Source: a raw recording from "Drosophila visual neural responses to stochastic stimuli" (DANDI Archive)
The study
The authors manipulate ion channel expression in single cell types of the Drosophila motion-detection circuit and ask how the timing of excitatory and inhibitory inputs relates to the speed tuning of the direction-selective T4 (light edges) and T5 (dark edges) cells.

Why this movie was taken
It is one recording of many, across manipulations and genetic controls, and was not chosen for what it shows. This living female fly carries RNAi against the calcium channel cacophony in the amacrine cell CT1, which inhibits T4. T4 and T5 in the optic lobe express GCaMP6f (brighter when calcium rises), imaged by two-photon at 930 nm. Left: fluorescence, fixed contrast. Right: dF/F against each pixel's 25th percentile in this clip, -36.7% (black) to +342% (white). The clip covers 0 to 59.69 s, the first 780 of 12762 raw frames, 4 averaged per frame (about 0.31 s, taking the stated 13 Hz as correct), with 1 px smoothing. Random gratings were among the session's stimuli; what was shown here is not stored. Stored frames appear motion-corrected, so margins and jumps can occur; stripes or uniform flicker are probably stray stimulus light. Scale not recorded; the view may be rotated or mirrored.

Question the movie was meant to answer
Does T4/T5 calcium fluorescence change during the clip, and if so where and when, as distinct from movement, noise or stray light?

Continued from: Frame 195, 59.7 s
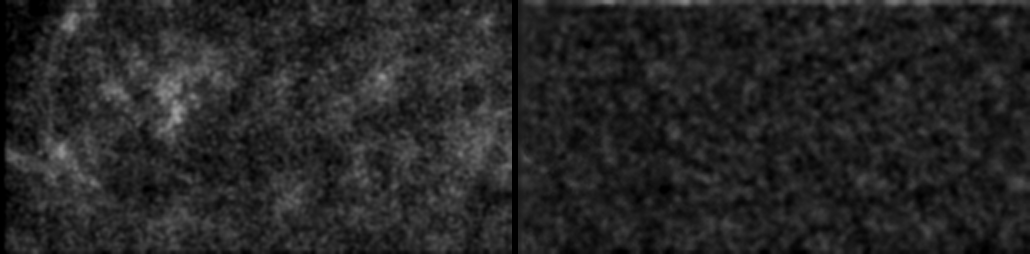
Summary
T4 and T5 neurons compare excitation and inhibition from neighbouring points in visual space. Preferred motion depolarises them, and GCaMP6f reports the resulting calcium. CT1 supplies some of T4's inhibition, which cacophony knockdown should weaken. Here the neuropil starts near rest, apart from a first cluster that emerges within about 1.5 s, through calcium or settling focus. Three waves of activity then cross the field. In the first, the two-lobed region ramps up from 9 s, the territory toward the nearby margin joins by 12.3 s, and activity then crosses a sharp boundary, through the lower margin at 13.5 s and an oblique band at 14.2 s, to the far edge by 14.5 s. The second runs the other way, from the far edge at 32.9 s to the nearby margin at 36.0 s. A weaker third follows that direction from 45.5 to 47.4 s. A faint response near 25 to 26 s may be a fourth. Far sites fall by half within about 0.6 s, while the nearby territory stays raised for many seconds. From about 54 s the cells are at rest until a slight rise at the very end.

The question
Yes, T4/T5 fluorescence changes, and calcium explains most of it. The ordered waves (12 to 14.5, 33 to 36 and 45.5 to 47.4 s) are local, advance from one set of processes to the next and leave landmarks in place, which neither movement nor stray light would produce. Other flies of this dataset, including a genetic control for another manipulation, show sweeps at the same clip times and in the same order, so a common stimulus schedule almost certainly drives them. Stray light is also present: from about 14 to 22 s and 36 to 46 s the far neuropil gains the same absolute amount in dim and bright tissue. Tissue shifts at 12.3 and 34.8 s sharpen some strands there, and the first cluster's slower changes remain ambiguous. The clip alone does not identify the stimulus or show any CT1 effect.

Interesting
First, the waves cross the same tissue in opposite orders, about 20 s apart. In fly lobula plate, T4/T5 terminals form topographic maps [PMC5047565], so the simplest reading is an edge swept one way and then back. I am confident of the orders, less of the stimulus. Aligning the stimulus log and mapping receptive fields would settle it.

Second, the background offset appears with the first two waves and falls near 24 and 46 s. Perhaps bright edges lit the screen at about 12 and 34 s and dark edges darkened it, so T4 would dominate the strong waves and T5 the weak ones; the weak response near 25 s would then be the first dark edge. This is a guess; separate T4 and T5 drivers would test it.

Third, the nearby territory takes up to five seconds to lose half its signal, whereas responding sites in four other flies, two of them with the same knockdown, typically do so in about 0.6 s. The slow tail is therefore unlikely to be a simple effect of the knockdown. Tapering drive, another compartment of the cells or slow depth drift could cause it, and volumetric imaging with a calcium-insensitive red marker would distinguish them.

